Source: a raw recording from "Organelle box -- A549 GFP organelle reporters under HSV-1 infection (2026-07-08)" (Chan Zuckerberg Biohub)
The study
Live A549 human lung adenocarcinoma cells, each well carrying one GFP-tagged organelle marker, are left uninfected or infected with mCherry-tagged herpes simplex virus 1 (HSV-1) at MOI 3 and imaged on a spinning-disk confocal every 3 h.

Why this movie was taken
It is one uninfected control field from well D5, one of 14 control fields (wells A5, D5) filmed with this marker alongside 21 infected fields (B5, C5). Four panels show one field: top left, GFP-ATP1B3, a plasma membrane marker (maximum projection, which may not span the whole cell depth); top right, label-free phase, one plane; bottom left, the virus's mCherry channel, one plane (no virus was added here); bottom right, Hoechst (DNA), one plane. There are 7 frames, at 0, 3, 6, 9, 12, 15 and 18 h after virus was added to the infected wells; 0.351 µm per pixel. Fluorescence has gamma 0.7 and fixed contrast, and the brightest parts can saturate. Bleaching, drift and focus are uncorrected. Cells can move, divide or detach unseen between frames. Fields of one well may overlap. The field was not chosen for what it shows.

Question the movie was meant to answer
Without virus, what happens over 18 h to the cells, their nuclei and the ATP1B3 signal, as a baseline for the infected wells?

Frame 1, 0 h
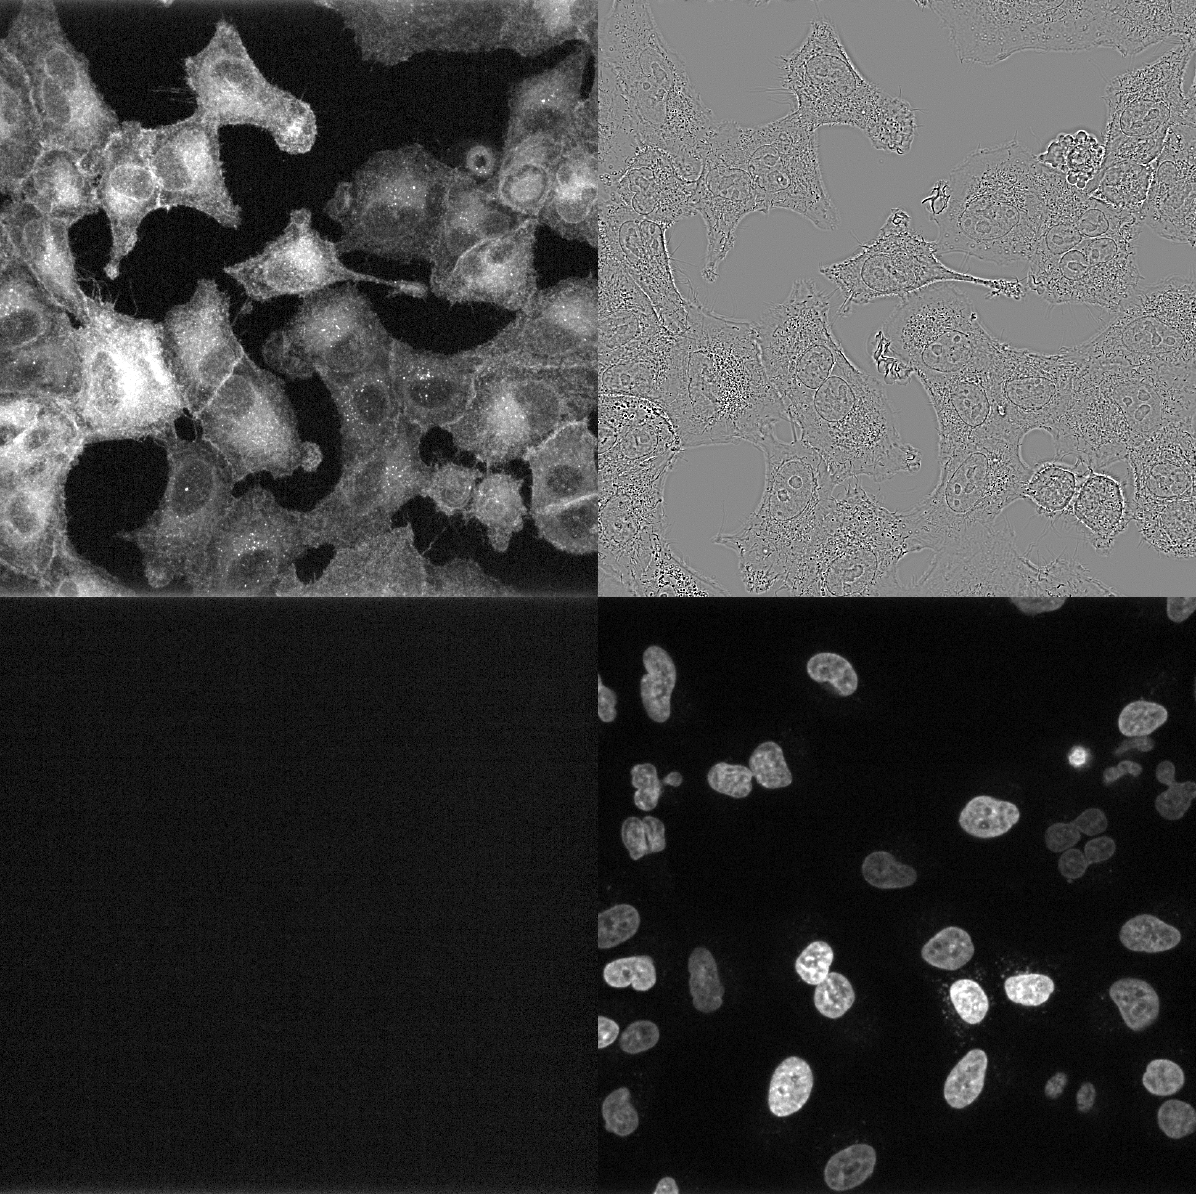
These uninfected A549 cells are a growing, incompletely packed epithelial layer, with about a quarter of the field still bare, and they set the baseline for HSV-1's effects on surface membrane, nuclei and survival. ATP1B3 is the β3 subunit of the Na,K-ATPase. From other work, β subunits help the catalytic α subunit fold and reach the plasma membrane, where the pump exports three Na⁺ for every two K⁺ imported, sustaining ion gradients and cell volume (PMC8192048).

ATP1B3 here outlines cell-cell contacts, free edges and fine filopodia or retraction fibres. It also forms a perinuclear haze and scattered puncta, probably protein in the secretory pathway and endosomes or lysosomes, although the projection also adds membrane above and below the nucleus to the haze. Its level differs widely between neighbours, most simply through unequal expression.

Most cells are spread and in interphase, with oval nuclei and textured chromatin. Cells bordering gaps extend protrusions, and one has a long, thin tail, suggesting migration. Two small, rounded neighbours, each with one small nucleus, are probably daughters of a recent division. Several nuclei are lobed or clustered in small units, so irregular nuclei exist without virus. Two cells with bright nuclei carry cytoplasmic Hoechst puncta. One cell is covered in blebs around a compact, intensely Hoechst-stained nucleus; it may be entering apoptosis or blebbing reversibly, and one frame cannot tell these apart. The mCherry channel is empty, as expected without virus.

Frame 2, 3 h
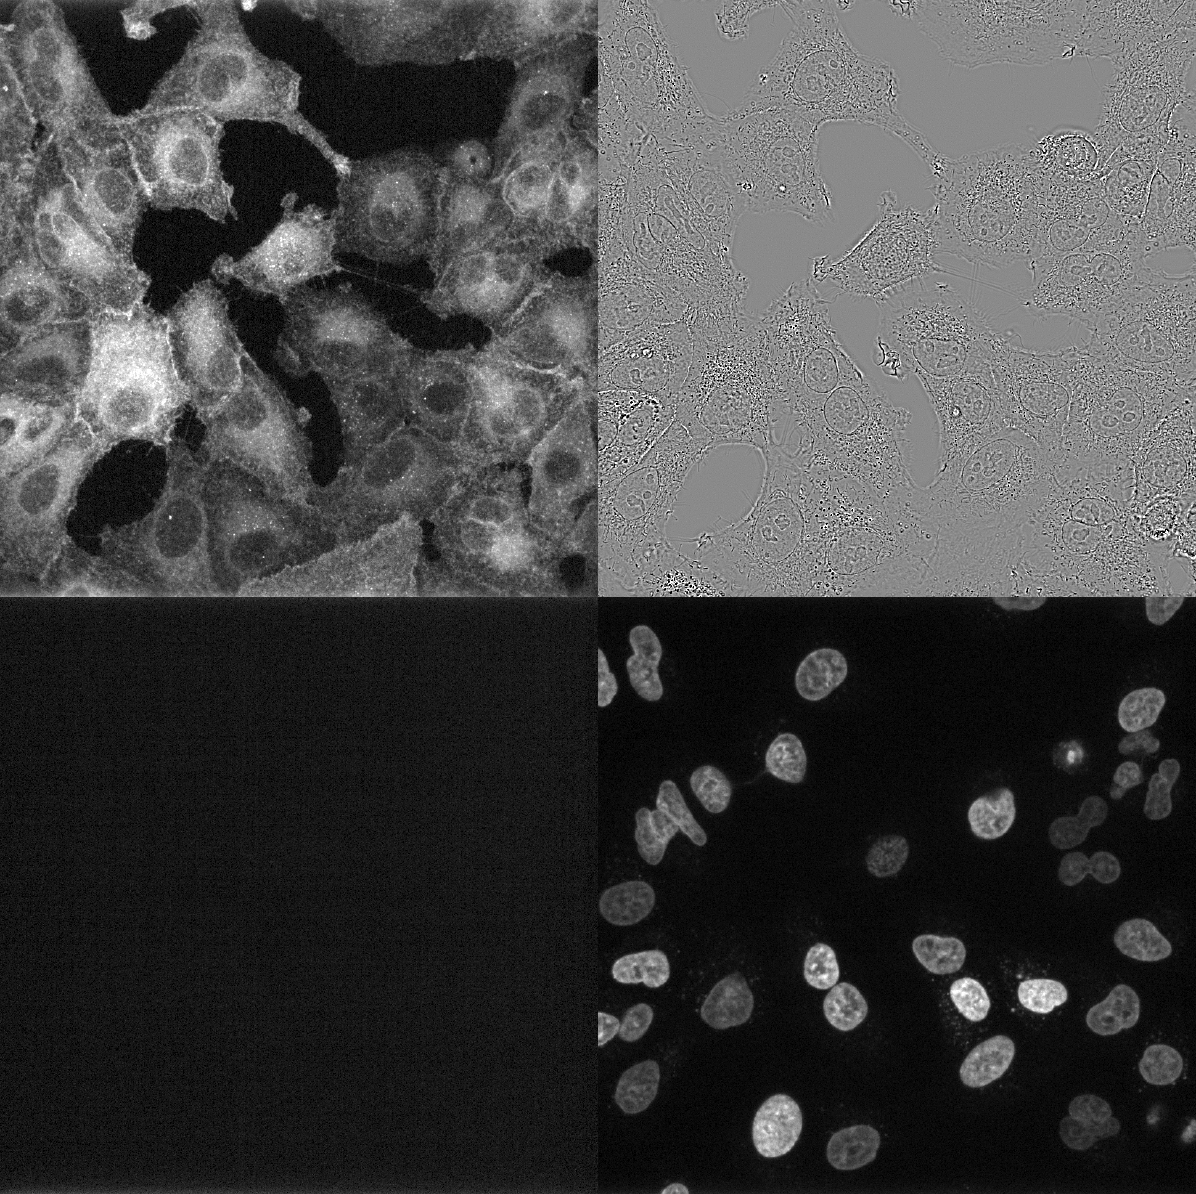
The uninfected layer is spreading into its gaps and dividing, so cell movement, shape change, new contacts and mitosis all belong in the baseline. Bare area has fallen from about 26% to 18% of the field. The upper gap-edge cell now reaches a weakly ATP1B3-positive neighbour with a long process. The tailed cell has withdrawn its tail, leaving a thin strand that is probably a retraction fibre, and has become more compact. A migrating cell does this when its rear adhesions release, but this cell's nucleus is also rounder and finely speckled, so it may be entering mitosis.

At the lower right edge, one of two neighbouring interphase nuclei has been replaced by two small, compact ones in rounded, refractile cells. This most likely reports a division completed or nearly so since 0 h.

Where the small rounded pair lay, there are now larger, clustered nuclear lobes with an ATP1B3 border between them. This fits daughters flattening after division, but displacement or incomplete separation is also possible.

Two nuclei that touched earlier have moved apart, joined by a faint Hoechst thread, probably a chromatin bridge from imperfect segregation. The bilobed nuclei persist. The blebbed cell is smoother and rounder, with only a small bright DNA core in the imaged plane; rounding out of focus could explain that, so its fate stays open.

ATP1B3 still marks borders and perinuclear membranes; bright puncta are fewer, though focus or bleaching could explain that. mCherry remains empty.

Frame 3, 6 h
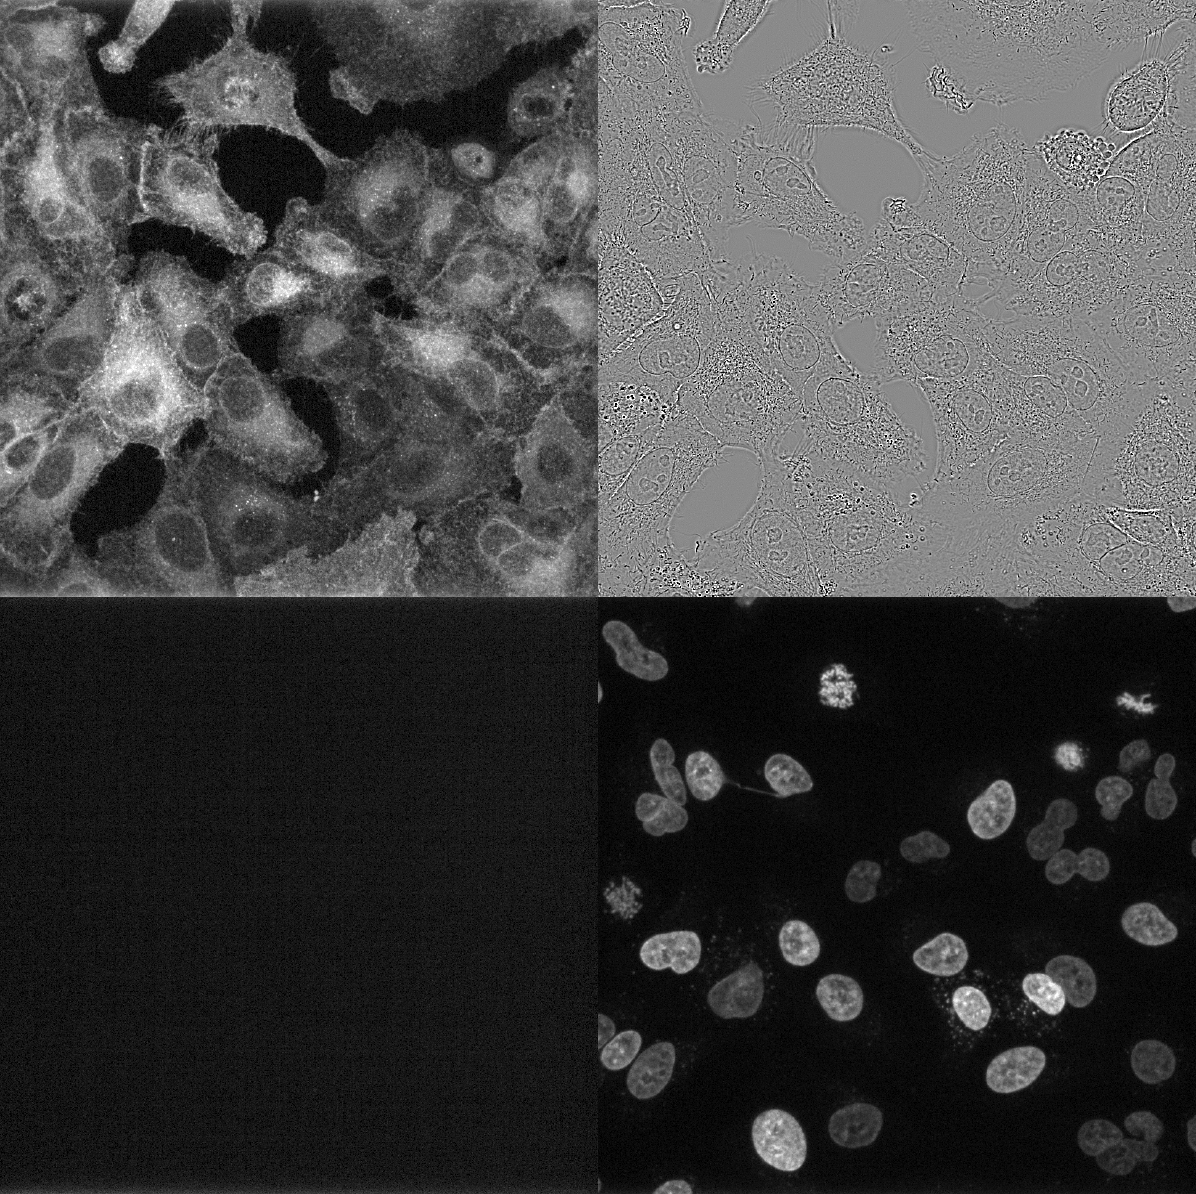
The uninfected layer is proliferating. Three cells are in mitosis: the upper gap-edge cell and one at the left have condensed, separate chromosome clumps, fitting prometaphase, while a rounded cell at upper right, held by retraction fibres, has a ragged bar of chromosomes, probably a plate forming or seen edge-on. In the first two, ATP1B3 no longer draws a clean nuclear rim, as expected once the envelope breaks down. The gap-edge cell is still spread and attached, so its rounding lags its chromosome condensation.

The compact, formerly tailed cell is replaced by two small neighbours with dim nuclei and bright juxtanuclear ATP1B3, probably its daughters, which favours mitotic entry as the reason for its compaction and speckled nucleus at 3 h. At the lower right edge, the two small, compact nuclei have enlarged into interphase ones.

Daughters and advancing neighbours have narrowed the central gaps. The Hoechst thread between two nuclei persists and now crosses an ATP1B3-marked border, strengthening the chromatin-bridge reading: the linked nuclei still appear to lie in two cells. The blebbed cell is again covered in blebs around compact, speckled DNA, so it has neither broken up nor recovered. mCherry remains empty.

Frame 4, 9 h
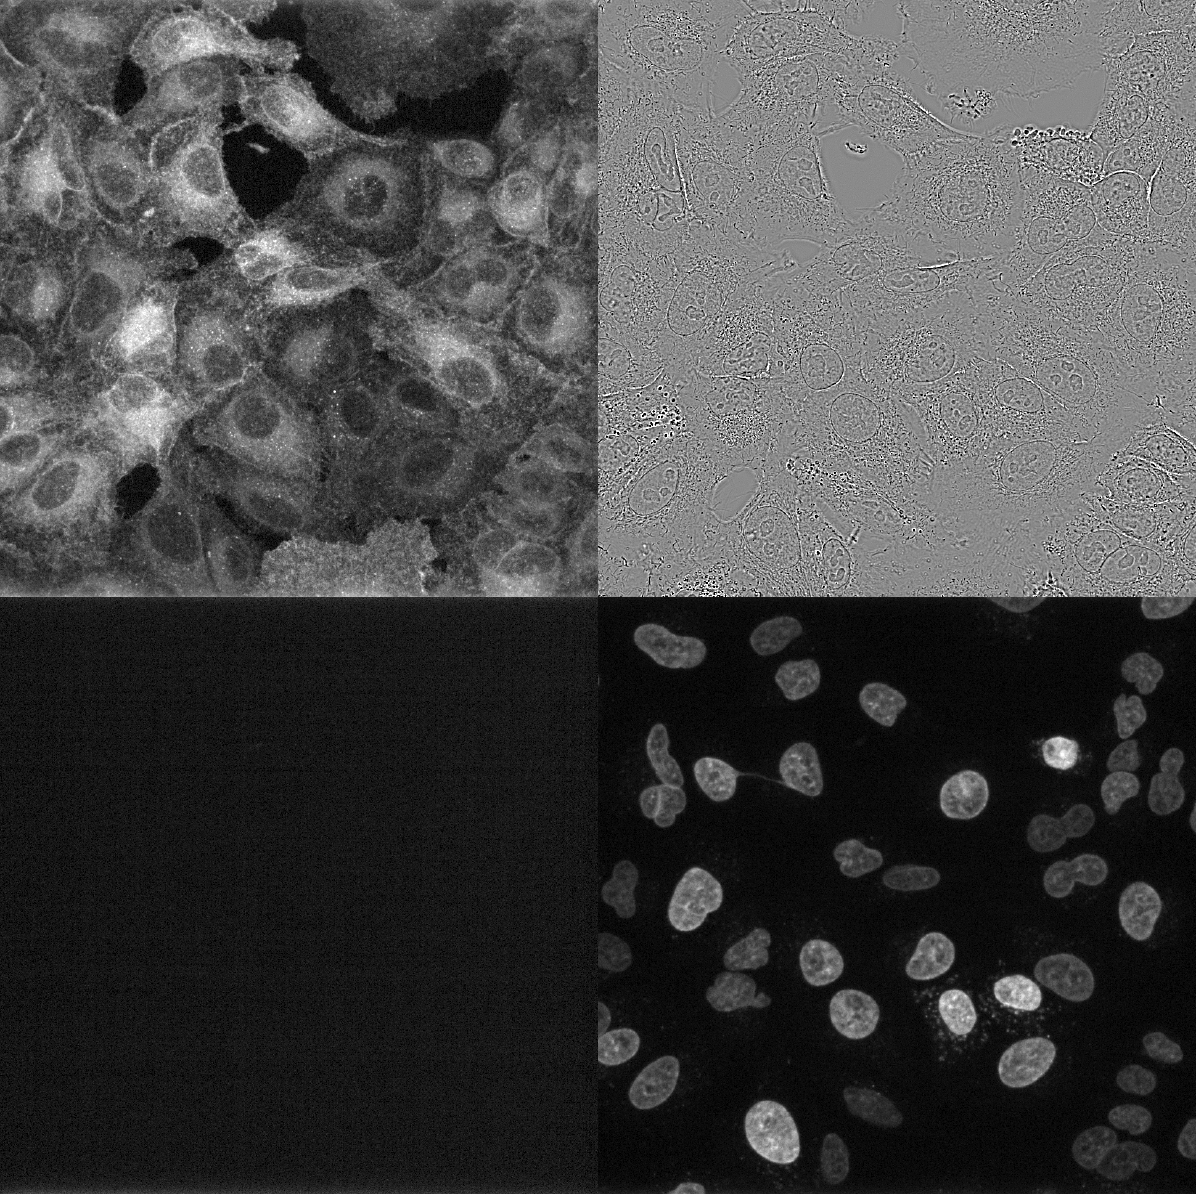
The uninfected cells are completing mitosis, and their daughters are helping to fill the layer, which now leaves only about 4% of the field bare against 12% at 6 h. All three cells caught in mitosis at 6 h now have nearby pairs of decondensed interphase nuclei in their place, so segregation and envelope re-formation fit within 3 h. The gap-edge cell's likely daughters have already spread, with perinuclear ATP1B3 restored. The brightest ATP1B3 cell, in interphase at 6 h, is replaced by two bright neighbours, implying a whole division between frames. Their nuclei are folded and one bears a bud, probably from uneven envelope reassembly or a lagging chromosome. Lower down, new pairs of small, dim nuclei suggest further divisions.

Gaps shrink as daughters and a cell advancing from above spread. The chromatin bridge persists.

The blebbed cell has flattened against its neighbours and its nucleus is larger and smoother, although blebs remain along its free edge. It is therefore probably alive, and its earlier condensation and rounding were reversible rather than apoptotic. mCherry shows no infection signal.

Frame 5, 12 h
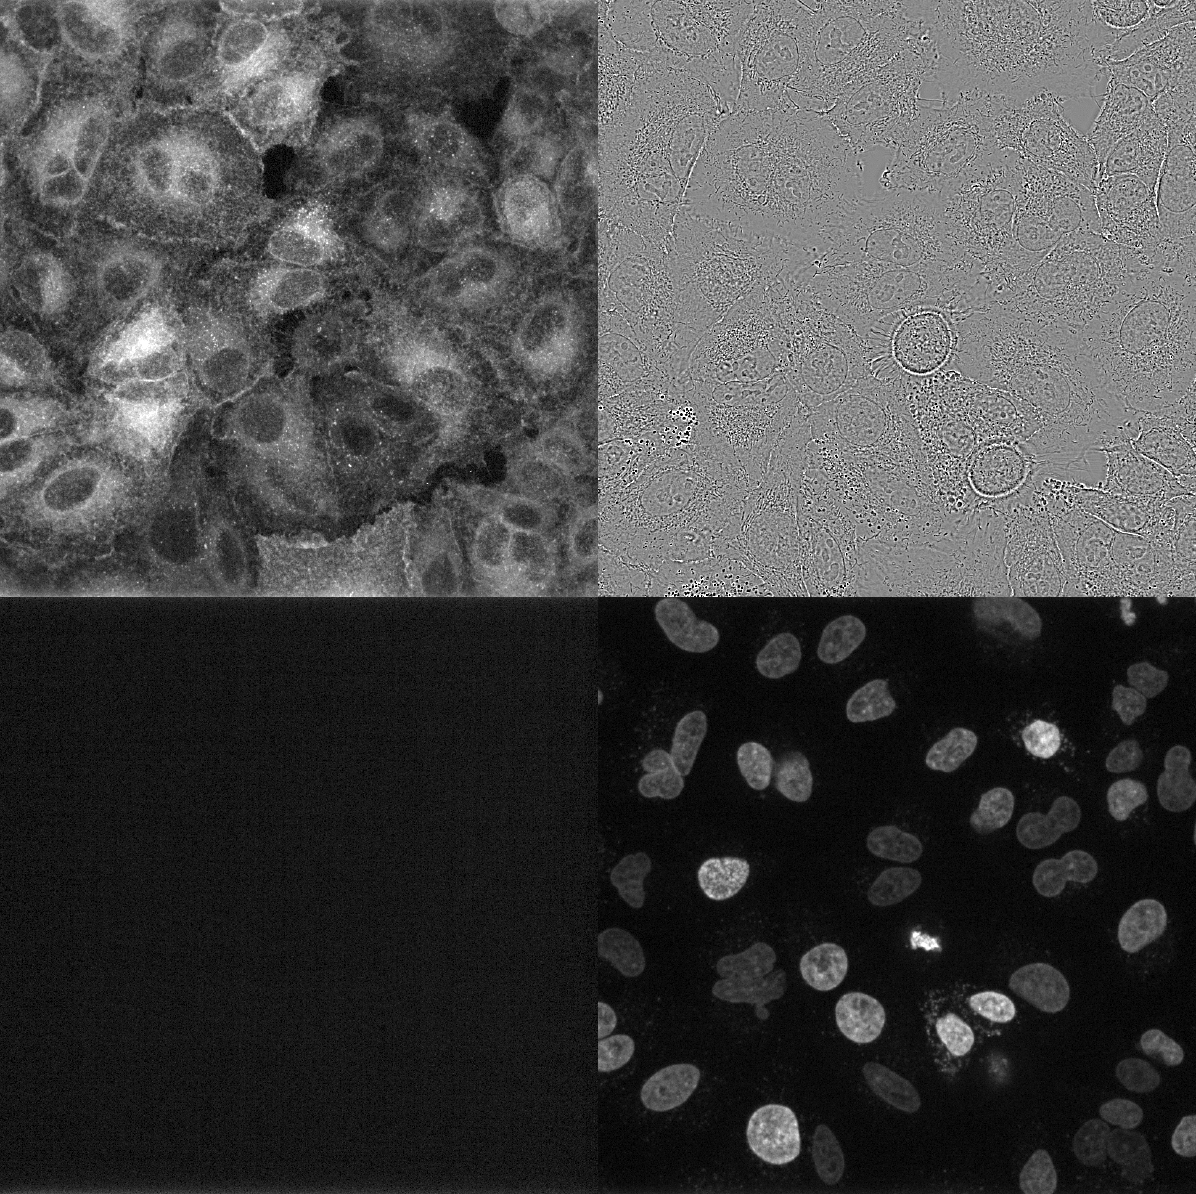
The uninfected layer keeps dividing, and mitotic rounding reopens space locally even as bare area falls to about 1% of the field. Two flat cells of 9 h have become spheres held by retraction fibres. One contains a condensed, ragged chromosome mass, fitting prometaphase or metaphase; the other's DNA lies out of focus. A new gap borders this second cell, probably where it withdrew. Neither has a bright ATP1B3 outline, perhaps because the projection misses their height or because these cells carry little marker. At the upper right edge a further rounded cell holds condensed chromatin, with a second condensed mass beside it, fitting anaphase or telophase; it is bright in ATP1B3, so rounding does not always hide the marker. A coarsely granular nucleus at left still has an ATP1B3 rim, suggesting prophase.

The large round nucleus below the upper gap is replaced by two, probably daughters, which now help close it.

The bridge-linked nuclei now lie side by side within one ATP1B3 outline, with no thread visible. The daughters probably remerged into a binucleate cell: in other cells, trapped chromatin delays abscission, and the furrow can regress if the bridge is not resolved (PMC8699595).

The once-blebbed cell has spread into the gap, confirming that it survived. mCherry remains empty.

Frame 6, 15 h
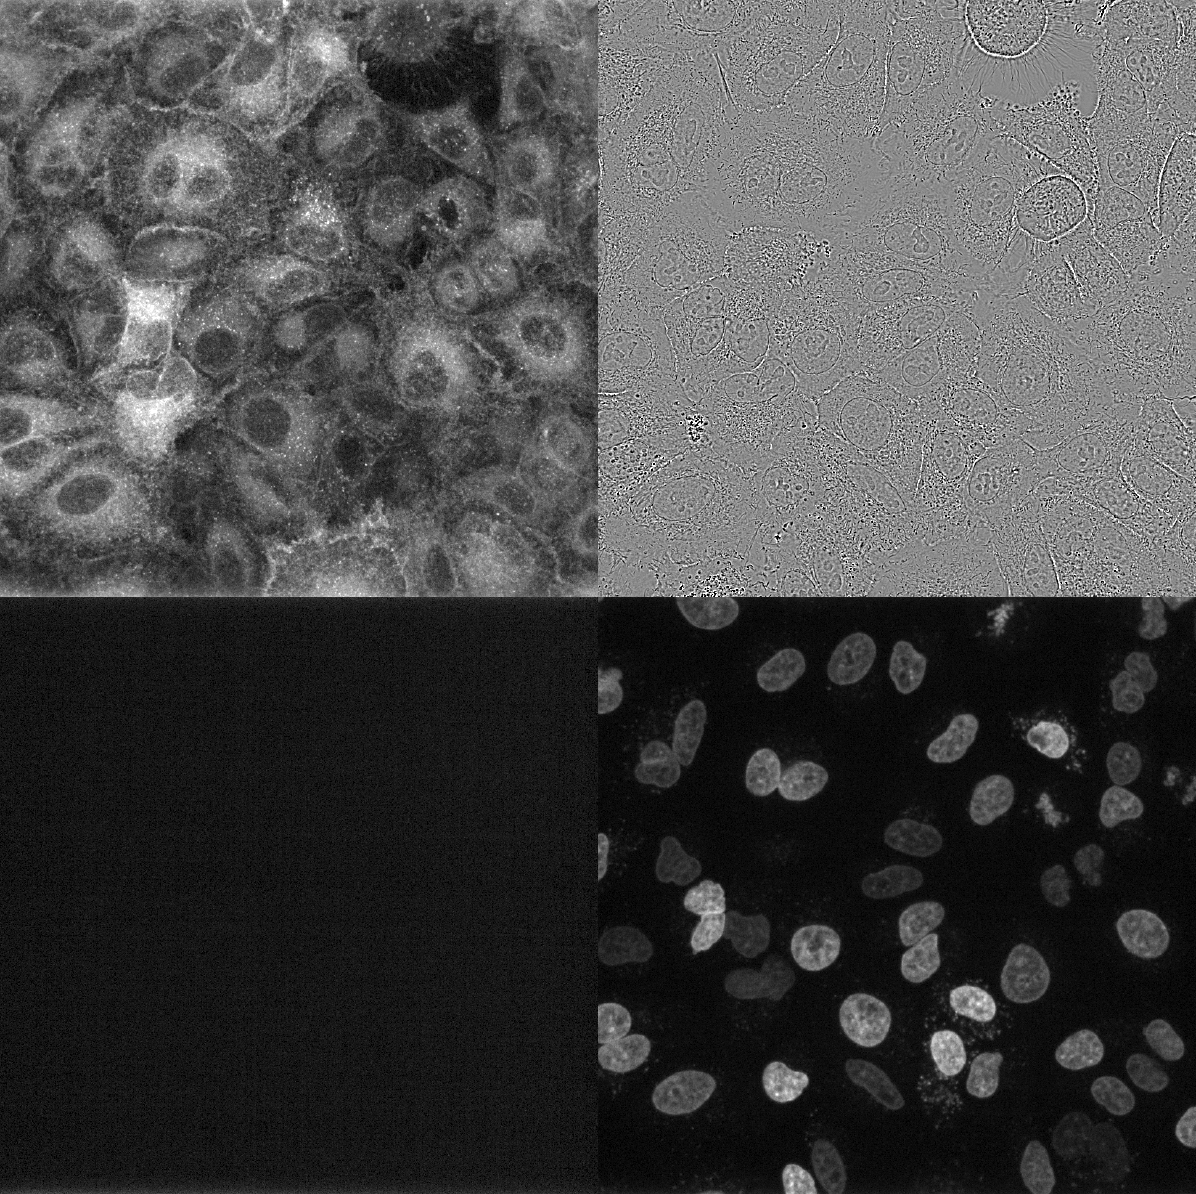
The uninfected layer is nearly confluent, and division still drives much of its change. The mitotic cell in the centre has been replaced by two touching interphase nuclei. The second sphere has flattened, with two nuclei nearby, so both cells probably divided. The granular nucleus at left is now a compact, folded pair, supporting the prophase reading, and a large bright nucleus near the lower edge is also replaced by two.

Lobed nuclei do not prevent division here: one bilobed nucleus has given way to ragged, condensed chromosomes in a rounded cell, another at the right edge to two clumps, possibly anaphase. A third is now two separate nuclei with a border visible between them, probably daughters.

Spreading cells have closed the older gaps. The largest opening now surrounds a flat cell at the top that has rounded into mitosis, its radial retraction fibres marking its former footprint.

The former bridge-linked nuclei still share one ATP1B3 outline, strengthening the binucleate reading. mCherry remains empty.

